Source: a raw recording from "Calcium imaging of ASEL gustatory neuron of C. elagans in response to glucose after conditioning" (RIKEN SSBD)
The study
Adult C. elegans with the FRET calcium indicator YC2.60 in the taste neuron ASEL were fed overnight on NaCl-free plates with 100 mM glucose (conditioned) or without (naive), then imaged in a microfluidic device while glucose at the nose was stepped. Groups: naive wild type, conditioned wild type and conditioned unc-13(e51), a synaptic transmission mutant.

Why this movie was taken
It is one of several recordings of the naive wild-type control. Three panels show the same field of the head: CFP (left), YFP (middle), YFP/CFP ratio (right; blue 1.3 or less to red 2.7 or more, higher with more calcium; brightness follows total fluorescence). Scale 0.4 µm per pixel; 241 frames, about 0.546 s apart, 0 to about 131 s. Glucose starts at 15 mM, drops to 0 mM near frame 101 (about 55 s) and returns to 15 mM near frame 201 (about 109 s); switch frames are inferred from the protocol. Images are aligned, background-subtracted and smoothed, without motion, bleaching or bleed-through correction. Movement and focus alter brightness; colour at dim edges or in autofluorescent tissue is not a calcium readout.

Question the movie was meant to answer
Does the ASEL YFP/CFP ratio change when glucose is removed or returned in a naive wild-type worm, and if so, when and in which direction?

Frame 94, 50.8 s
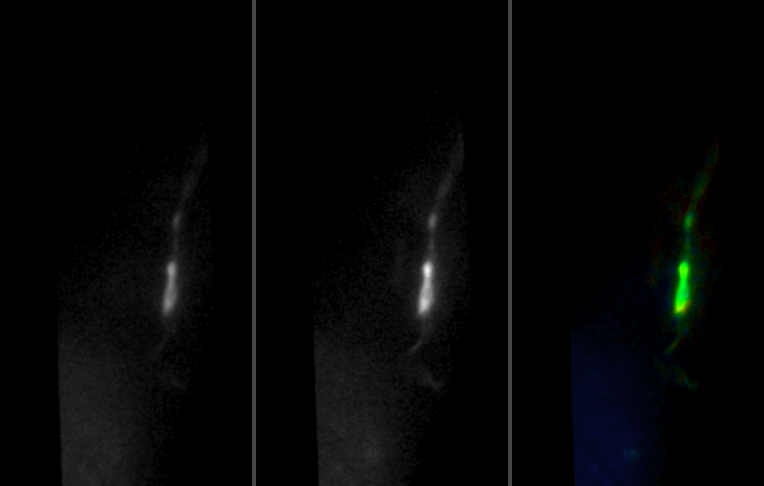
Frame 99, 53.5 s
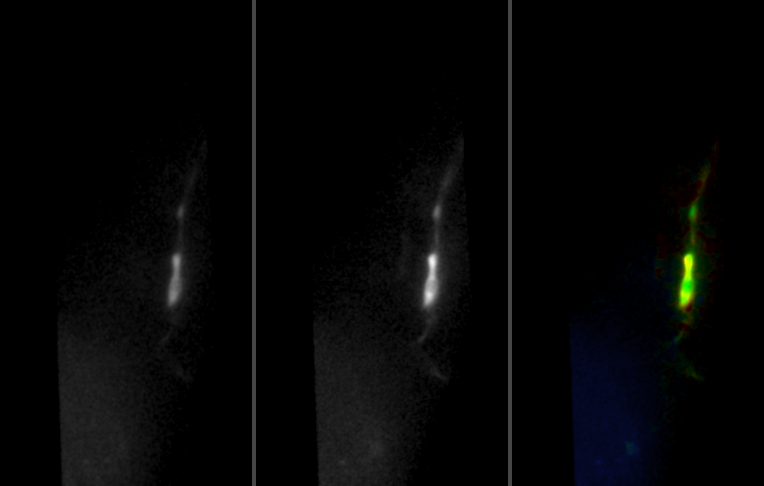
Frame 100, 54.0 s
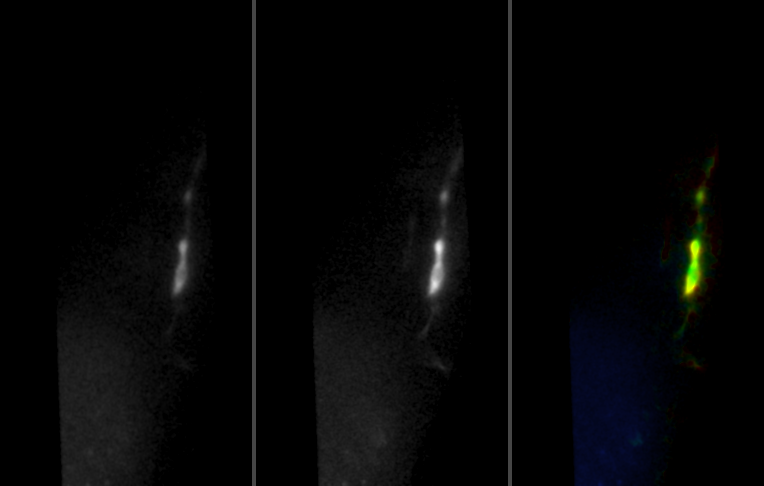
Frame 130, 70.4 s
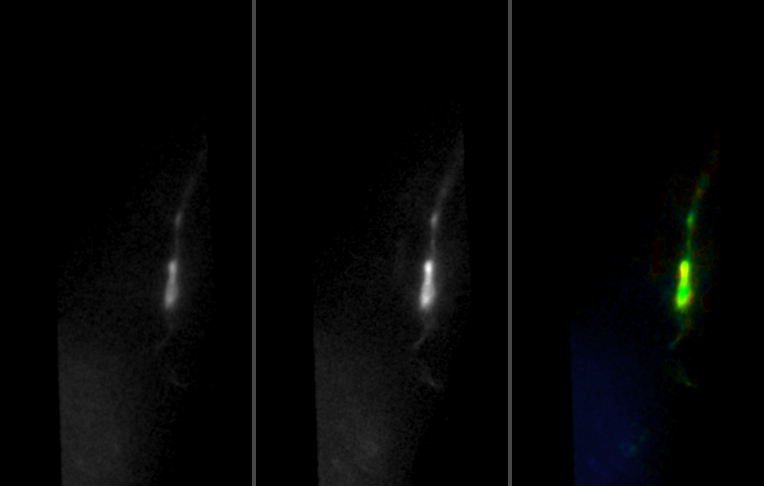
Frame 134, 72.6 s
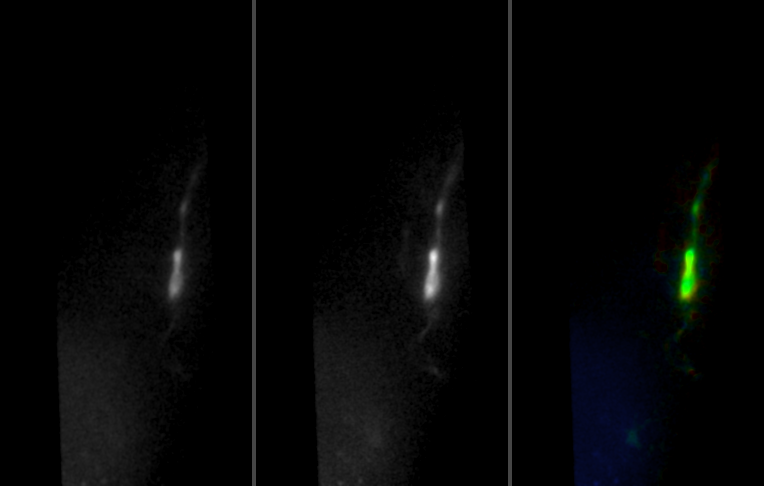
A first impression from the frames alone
ASEL calcium jumps at glucose removal even though the neuron is already active. Seen: the soma ratio is flat near 2.2 until 54.6 s, reaches about 2.5 at 55.7 s and 2.6 by 56.8 s, holds to about 60 s, then falls to about 2.2 by 70.4 s while glucose is still absent. It is the fastest and largest rise in the recording. CFP dims, and the soma is nearly still during the steepest part. Established: ASEL is known as an ON cell for NaCl increases, so a rise on removal of another solute is a notable polarity. Inference: this is a transient OFF response. The step is small here perhaps because entry, the sensor or the display range was near its ceiling; the rear soma reads at the top of the scale. The earlier notes report jumps at the same time in other naive worms, which makes chance less likely.

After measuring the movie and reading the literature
Taste neuron fires when sugar is removed
In this worm the taste neuron ASEL shows a sharp calcium rise at the inferred moment of glucose removal, on top of spontaneous activity, as the source paper already reports for such worms; no mock switch is available to prove that glucose itself is the cause.

What cannot be shown comes first. There is no mock switch, recorded switch time or sensory mutant here, so these movies show a rise locked to the inferred switch frame, not that glucose causes it.

Seen. ASEL is best known as a cell that fires when salt rises. In this naive worm its ratio goes from 2.20-2.25 in frames 98-101 to 2.65 at frame 108, and returns to 2.16 by frame 130 while glucose is still absent. CFP drops 14% with YFP flat. The rise from frame 101 appears in 6 of 6 movies: 4 of 4 naive worms, one conditioned, one unc-13. It is the fastest rise of the recording in 3 of 6. Shifting the traces never reproduced the alignment of the naive worms in 20,000 trials, with or without this worm. In this worm alone p is 0.0125, and in the conditioned and unc-13 worms 0.03 and 0.04, so single traces are weak evidence.

Against the reading. The step here is the smallest of six. An earlier spontaneous rise is larger (0.6 against 0.43). The ratio was climbing from frame 93, so the plateau was short. The head moved 19 px just before the step. Eight other moves of 15 px or more in this movie changed the ratio by at most 0.11, against 0.37, and three other worms were still before the same rise; but a few moves in naive 3, conditioned WT and unc-13 did go with changes of 0.3-0.7. Glucose return gives no rise in 6 of 6, but my test did not confirm a faster fall either (p = 0.055 in six).

Could processing produce it? Panel alignment, smoothing and frame-by-frame background subtraction apply to every frame, so they do not predict a rise at 101-102 in six separately scaled movies. Background changes would also move the autofluorescence ratio, which stayed 0.85-0.92 at sampled frames. The display range clips the colour panel only; I used the grey ones. Bleed-through and bleaching are uncorrected and make absolute ratios unreliable. Movies were a subset chosen by the archive interface.

Source. PMC10503759, opened, states the ASEL response to glucose decrease, its absence in ASER and its presence in unc-13, and the polarity opposite to Na+. Buffer was set to 350 mOsm with glycerol. I read text and captions, not figures.

What is left as new is little: one worm that was already active stepped weakly. The ceiling explanation is untested, and the step does not follow the pre-switch ratio across six worms (r = -0.02). Because R0 is taken at 5-15 s, when this worm had a spontaneous event, its normalised response is understated.

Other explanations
1. Spontaneous event alone: about 5-10% in this worm (p = 0.0125 before weighing that it was already active); effectively excluded across the 4 naive worms. It probably explains the climb before the switch.
2. Movement or focus: under 3%. For: 19 px shift at frames 99-101. Against: 8 other shifts of at least 15 px in this movie were followed by ratio changes of only -0.08 to +0.11, against +0.37; in naive 3, naive 10 and conditioned WT 1 the head moved 0.3-3.2 px before the same rise. Not for my reading: in unc-13 several moves go with changes of 0.3-0.7, in naive 3 one with 0.32 and in conditioned WT 1 one with 0.31, which may be spontaneous activity or movement.
3. Valve, pressure or flow response: about 5-8%, not excluded, no mock switch. Against: no rise at the return switch in 6 of 6; the paper says ASER does not respond to glucose.
4. Osmotic response: about 5%. Methods: buffer adjusted to 350 mOsm with glycerol; matching of each solution is not spelled out.
5. Ceiling makes the step small: display excluded, because the grey panels are unclipped; sensor or cell ceiling untested.
6. Indirect input to ASEL: about 15%. Precedent: ASEL responds to benzaldehyde removal through AWC (PMC4577979). Against: kept in unc-13 in the paper.

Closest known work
PMC10503759 (opened): same experiment and very probably the same data; reports the OFF response and opposite polarity to Na+. Left over: only this worm's prior activity and small step, n = 1.
PMC6401061 (opened): ASEL gives all-or-none depolarisation to NaCl increases; other solute, opposite polarity.
PMC4577979 (opened): ASEL responds to benzaldehyde removal, dependent on AWC; an odour, indirect.
PMC6333676 (abstract only): ASEL/ASER excitatory/inhibitory switch with NaCl; salt only.

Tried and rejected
Display clipping, mask and background choice, duplicate frames, autofluorescence drift: none explains the step. Motion: speed uncorrelated with |dR|, r = -0.03, and displacement events tested. Chance: circular shifts for 6, 4, 3 and 1 movies. Ceiling by step against pre-switch ratio: not supported. Return switch: no rise in 6 of 6, and the faster-fall test was not significant in any group (six worms p = 0.055, four naive p = 0.09, this movie p = 0.65), so my test did not reproduce the paper's averaged drop. Soma-versus-dendrite order: unresolved, bead dim.

